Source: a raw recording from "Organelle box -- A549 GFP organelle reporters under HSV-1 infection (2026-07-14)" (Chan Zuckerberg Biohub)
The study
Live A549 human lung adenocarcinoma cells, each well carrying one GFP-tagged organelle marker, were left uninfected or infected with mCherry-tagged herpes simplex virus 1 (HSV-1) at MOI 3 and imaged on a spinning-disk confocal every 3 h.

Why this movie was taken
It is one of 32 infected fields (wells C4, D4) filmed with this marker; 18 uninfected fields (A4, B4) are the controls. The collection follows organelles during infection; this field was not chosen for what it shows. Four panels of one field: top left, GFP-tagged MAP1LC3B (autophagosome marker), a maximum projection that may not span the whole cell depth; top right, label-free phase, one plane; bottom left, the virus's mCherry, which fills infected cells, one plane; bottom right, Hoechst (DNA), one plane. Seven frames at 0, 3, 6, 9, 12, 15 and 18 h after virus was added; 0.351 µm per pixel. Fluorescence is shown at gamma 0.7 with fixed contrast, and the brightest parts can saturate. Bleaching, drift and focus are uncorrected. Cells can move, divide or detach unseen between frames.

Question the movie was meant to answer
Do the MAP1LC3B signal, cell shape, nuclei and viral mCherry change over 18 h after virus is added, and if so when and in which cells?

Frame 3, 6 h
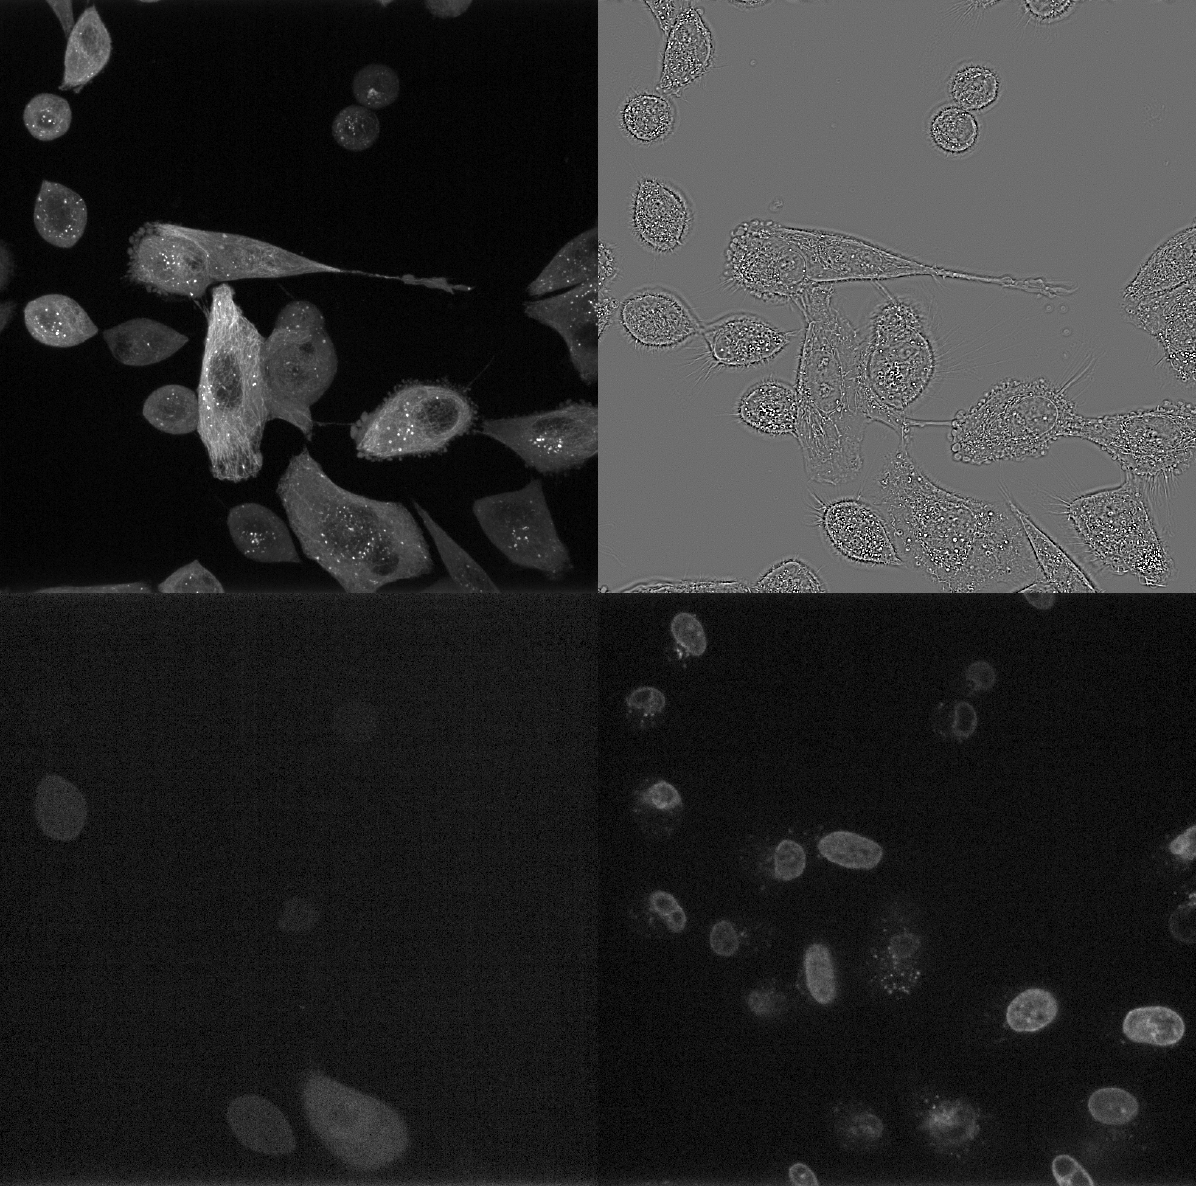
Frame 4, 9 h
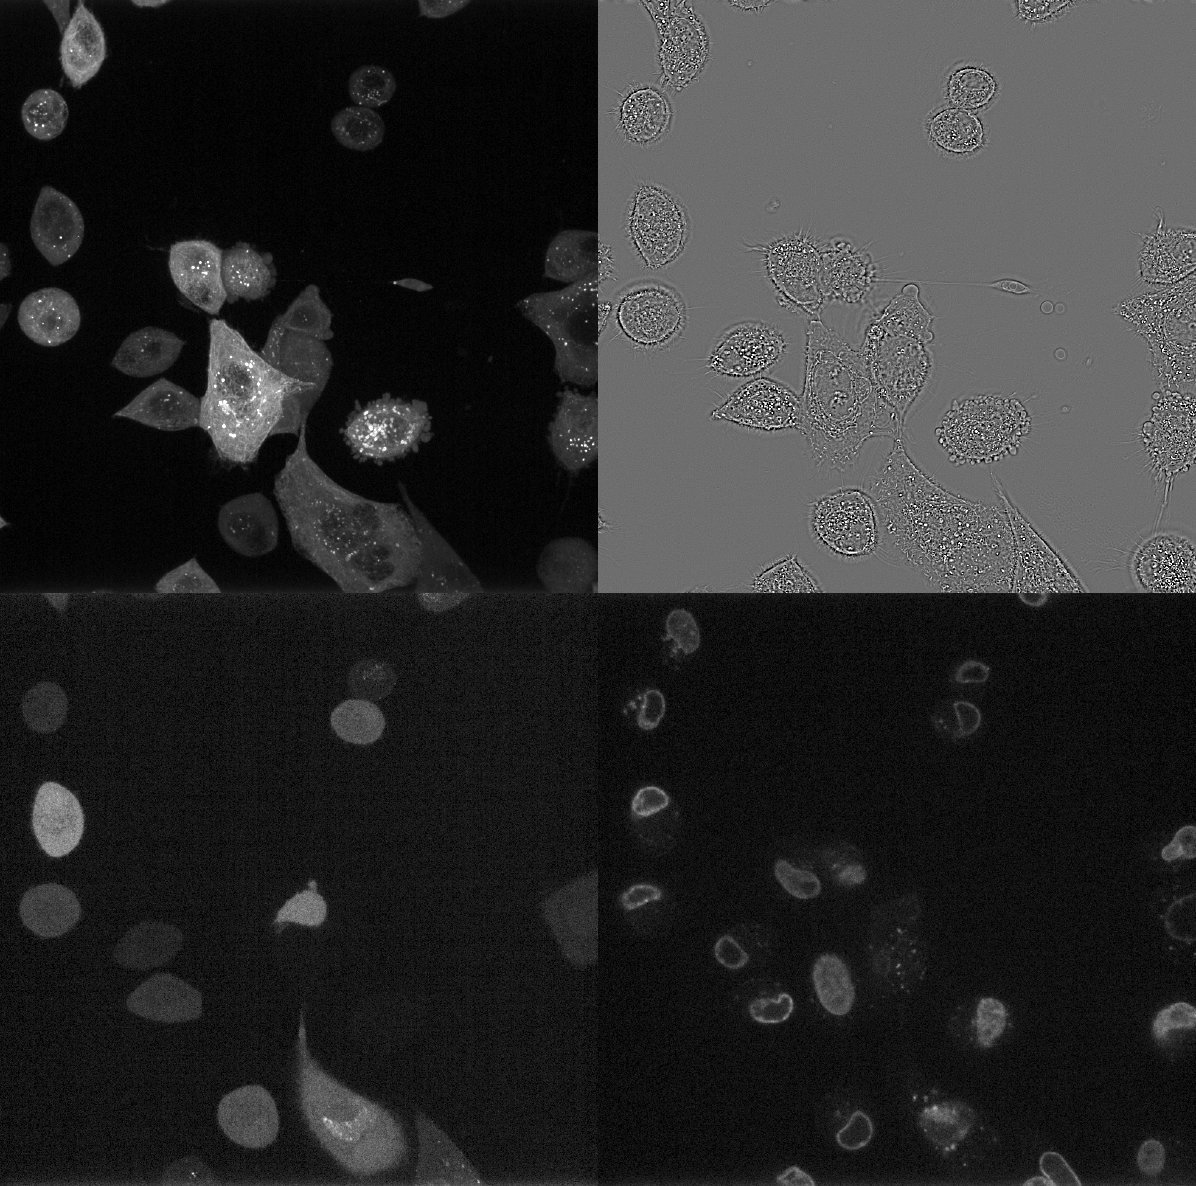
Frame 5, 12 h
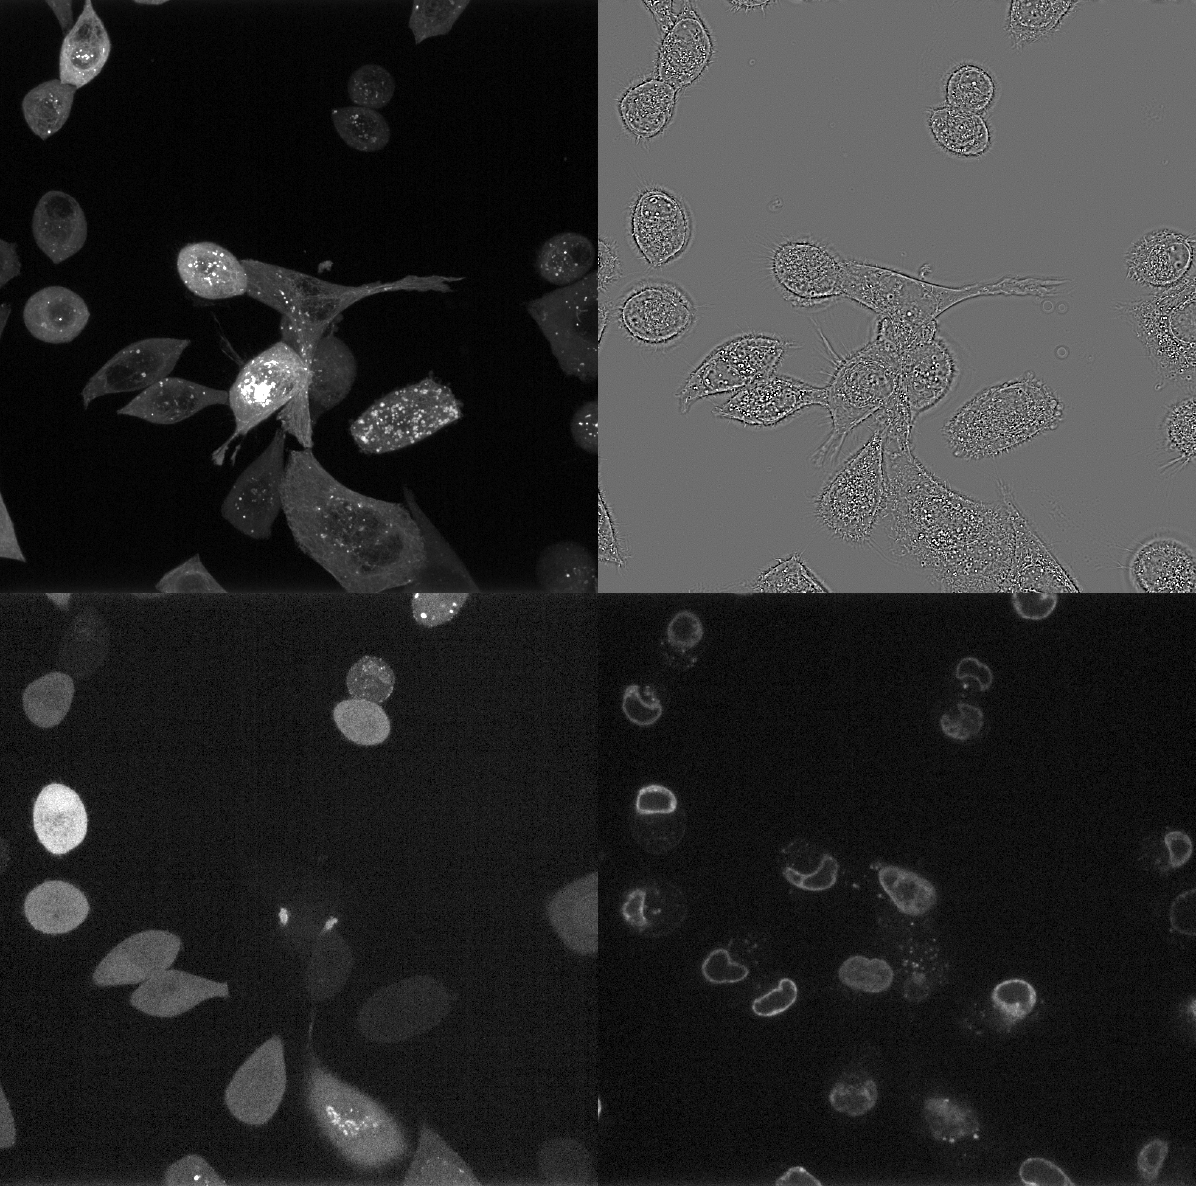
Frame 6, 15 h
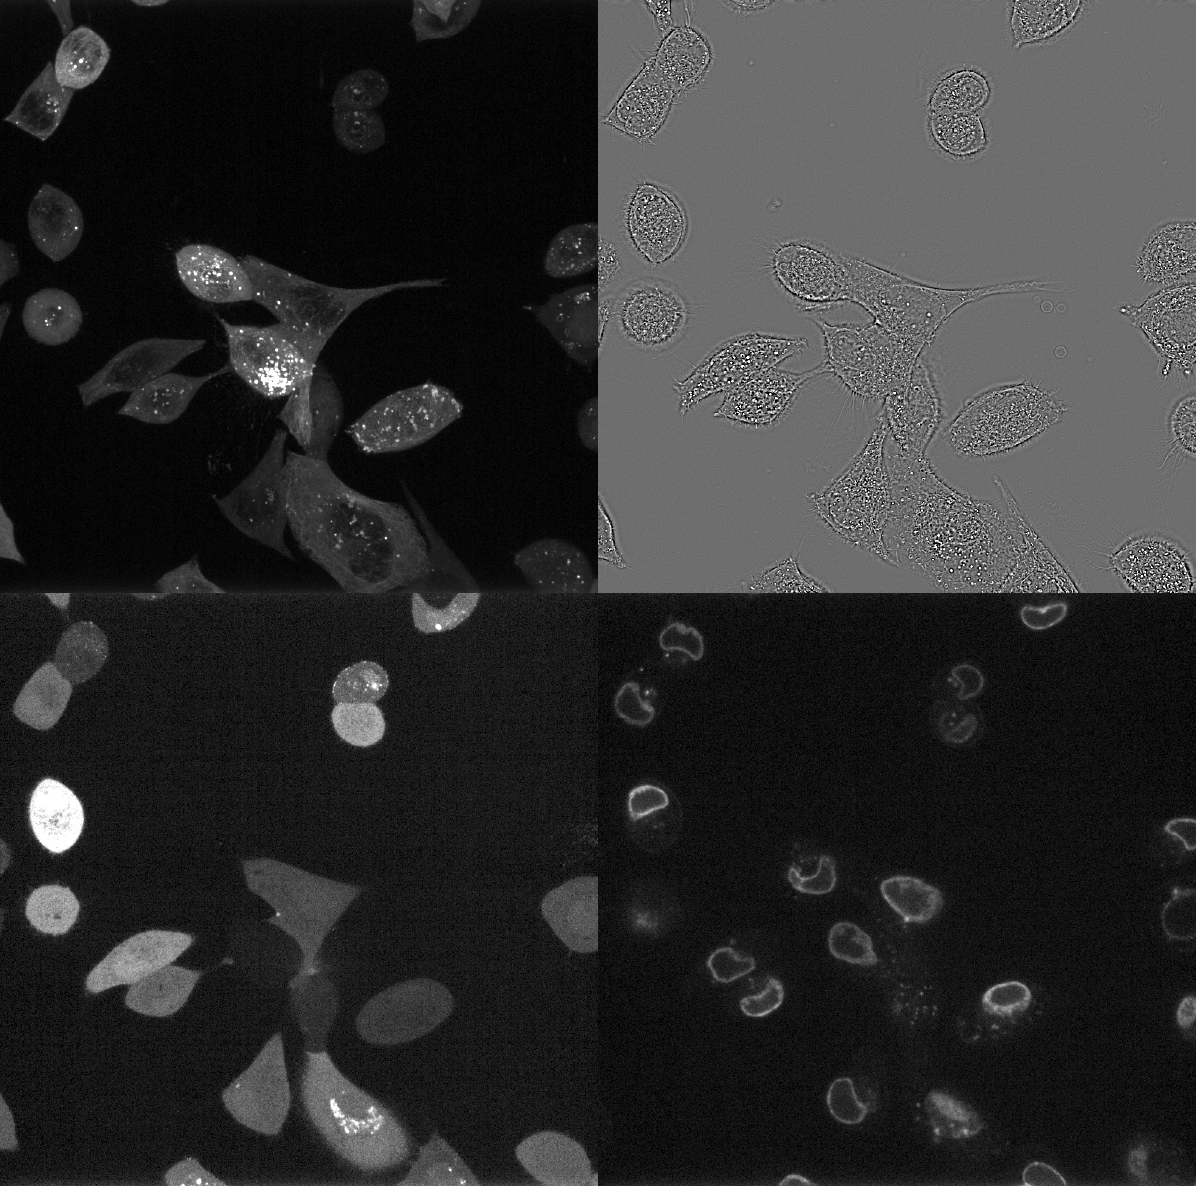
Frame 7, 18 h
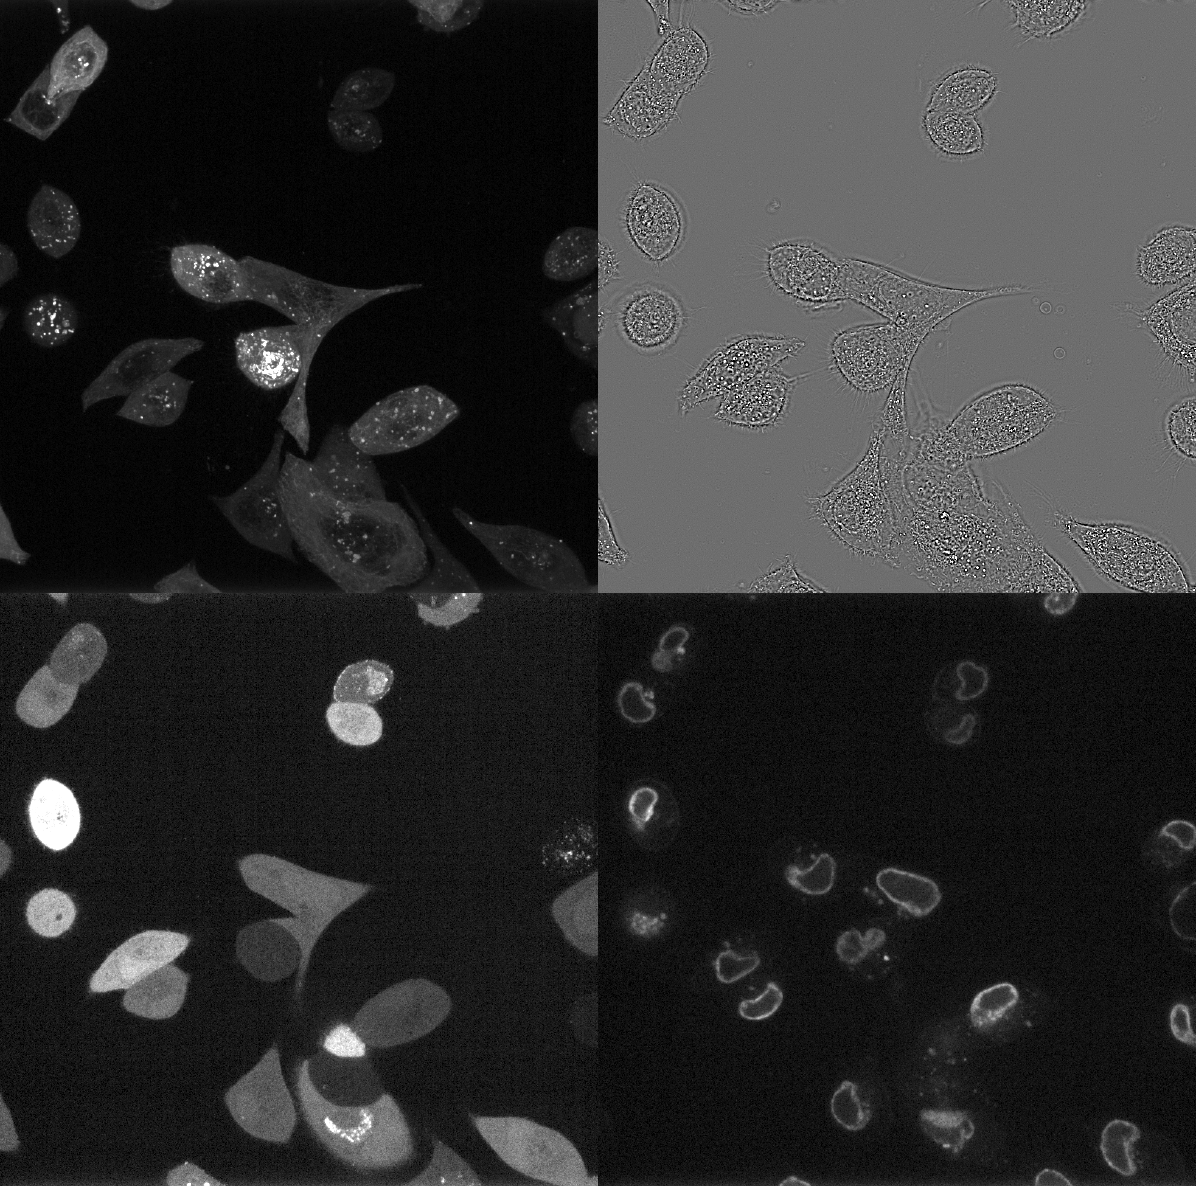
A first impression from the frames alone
Late switch of LC3B from diffuse to punctate in a long-infected cell. This cell stays mCherry-positive and mostly diffuse for hours, its puncta declining to 15 h. By 18 h it is packed with bright puncta, and the notes measure diffuse LC3B more than halving while puncta rise about fourfold. Reporter shutoff alone would dim both pools, so the pool was probably moved onto membranes or into aggregates. Candidates are late escape from viral restraint of autophagy, blocked clearance, LC3 conjugation to non-autophagosomal membranes (CASM), or aggregation in a dying cell. It is abrupt within one 3 h gap and prominent in one cell, whose nucleus also left the focal plane.

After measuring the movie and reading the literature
One late-infected cell abruptly clumps its LC3B
In one herpes-infected lung cancer cell, an autophagy marker that had been mostly spread out and fading was found gathered into dozens of bright spots at 18 h, three hours after it was last seen diffuse; one cell did this, and the images cannot say why.

What limits this comes first: it is one cell, no lipidation, flux, lysosome or viability marker exists, and the z-stacks that would settle depth are not in the movie. The cause is untested.

The cell is round and infected, with mCherry first clear at 9 h. From 6 to 15 h its GFP-LC3B faded and bright puncta became weaker (44 to 7 at a fixed threshold; a contrast-scaled count fell only 48 to 37). At 18 h puncta excess was 4.6 times the 15 h value, puncta held 56% rather than 9% of cell GFP, and the puncta-free level was 59% lower. Compared with 6 h, however, puncta are not clearly more abundant. The novelty at 18 h is the loss of the diffuse pool together with the return of puncta.

Could the projection have made this? The rest of the field kept its GFP level and sharpness, and the cell kept its mCherry and phase texture, so bleaching, display scaling, leakage or a field-wide focus shift do not explain it. A maximum projection over incomplete depth could still have missed puncta at 15 h, and it favours bright spots; I leave about 10% for that. The archive's full stacks could test it.

Redistribution of LC3B into bodies is the best reading. I first favoured the onset of death, since the cell lost 22% of its area and its Hoechst pattern was already odd at 15 h. A direct test weakened this: of six strongly positive intervals with comparable shrinkage, only this one switched, and four of the other five lost puncta fraction. The Hoechst change may be a tangential slice. Autophagosomes, single-membrane conjugation, blocked clearance and aggregates remain open.

The event is rare: 2 of 196 infected-field intervals meet the rule, the other being a weak case at mCherry onset in D4_3, and 1 of 26 intervals starting strongly mCherry-positive. The neighbour above gained puncta weakly in the same frame. In controls, whole-cell linking was sparse (11 intervals), and a nucleus-seeded measure gave 4 hits of 182, as many as the 4 of 303 in infected fields. By eye none of the control hits resembled this cell, but infection dependence is not established.

Late stimulation of autophagosomes by HSV-1 is reported in macrophages (PMC3185561); infected glial cells show fewer GFP-LC3 puncta at 24 h (PMC11194409), and LC3-I falls from 8 h in H4 cells (PMC11311385). GFP-LC3 can aggregate without autophagy (PMC12294389). What remains new is one abrupt conversion in a live epithelial cell, not found in print in a limited open-access search. The observation is sound, the mechanism open, the interest modest.

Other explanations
These concern the cause or nature of the bodies and can overlap. 1. New autophagosomes, or escape from viral restraint: about 20%. For: discrete cytoplasmic bodies. Against: 25 of 26 strongly positive intervals did not switch, so time with virus is not sufficient; needs lipidation and flux tests. 2. Blocked clearance: about 10%. Alone it predicts gradual rise; puncta signal fell until 15 h, though a 3 h gap could hide a fast block. Needs bafilomycin or a tandem reporter. 3. CASM on damaged endolysosomes: about 12%. Fits the loss of diffuse pool; no lysosome marker, no clear rings at this resolution. Needs an ATG16L1 WD40 mutant. 4. Non-lipidated GFP-LC3 aggregates, with or without dying: about 20%. Needs G120A. 5. Depth artefact: about 10%. The projection may not span a tall round cell, and the nucleus was out of focus at 15 h. Against: diffuse GFP halved while mCherry rose, phase texture unchanged. Needs the archive's z-stacks. 6. Bleaching or reporter shutoff alone: under 3%; explains fading, not the puncta gain. 7. Mistracking or replacement: under 3%; same position, shape and dark mCherry hole at 15 and 18 h (images).

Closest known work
Nearest: PMC3185561 (opened, passages), a review stating that HSV-1 inhibits autophagy in fibroblasts and neurons but stimulates autophagosome formation in the late phase of macrophage infection, including nuclear-membrane-derived structures. Same: late gain of autophagic structures after early inhibition. Differs: macrophages, not a live epithelial single cell. What is left as new: one abrupt single-cell conversion with loss of the diffuse pool. PMC11194409 (opened, passages): GFP-LC3 puncta at 24 h in infected glial cells, fewer than mock on average; opposite direction, fixed cells. PMC11311385 (opened, passages): LC3-I falls from 8 h in infected H4 cells by blot, and LC3-II is reduced; matches slow fading, not the switch. PMC12294389 (opened, passages): cytoplasmic GFP-LC3B puncta in HSV-1-infected cells, and a warning that overexpressed GFP-LC3 can aggregate without autophagy. PMC3416809 (opened, passages): GFP-LC3 co-localises with a virion protein in resistant gro29 cells, not in parental cells. PMC9655901 (opened; passages returned gave no late-phase LC3 data). PMC10561555 (not opened; search result): lysosome damage triggers direct ATG8 conjugation, a lead for the CASM rival.

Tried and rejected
The first segmentation failed to list the focal cell, so its null was discarded; the revised detector finds it. Control fields gave only 11 links there, so a nucleus-seeded measure was added; it finds the focal cell but also gives control hits, inspected in a check. Shrinkage as a predictor of puncta gain was tested and came out against the terminal-stress reading. Hoechst brightening at 18 h was not used as proof of condensation: single plane. A second late switch was sought in C4_1: two cells gain bright puncta, but their diffuse pool does not fall and mCherry is absent or faint. Clock times for the six-frame D4 movies are not given, so no timing claim is made from them. Not runnable here: z-stacks, viability dye, G120A, bafilomycin, WD40 mutant, ICP34.5 mutant, frames after 18 h.

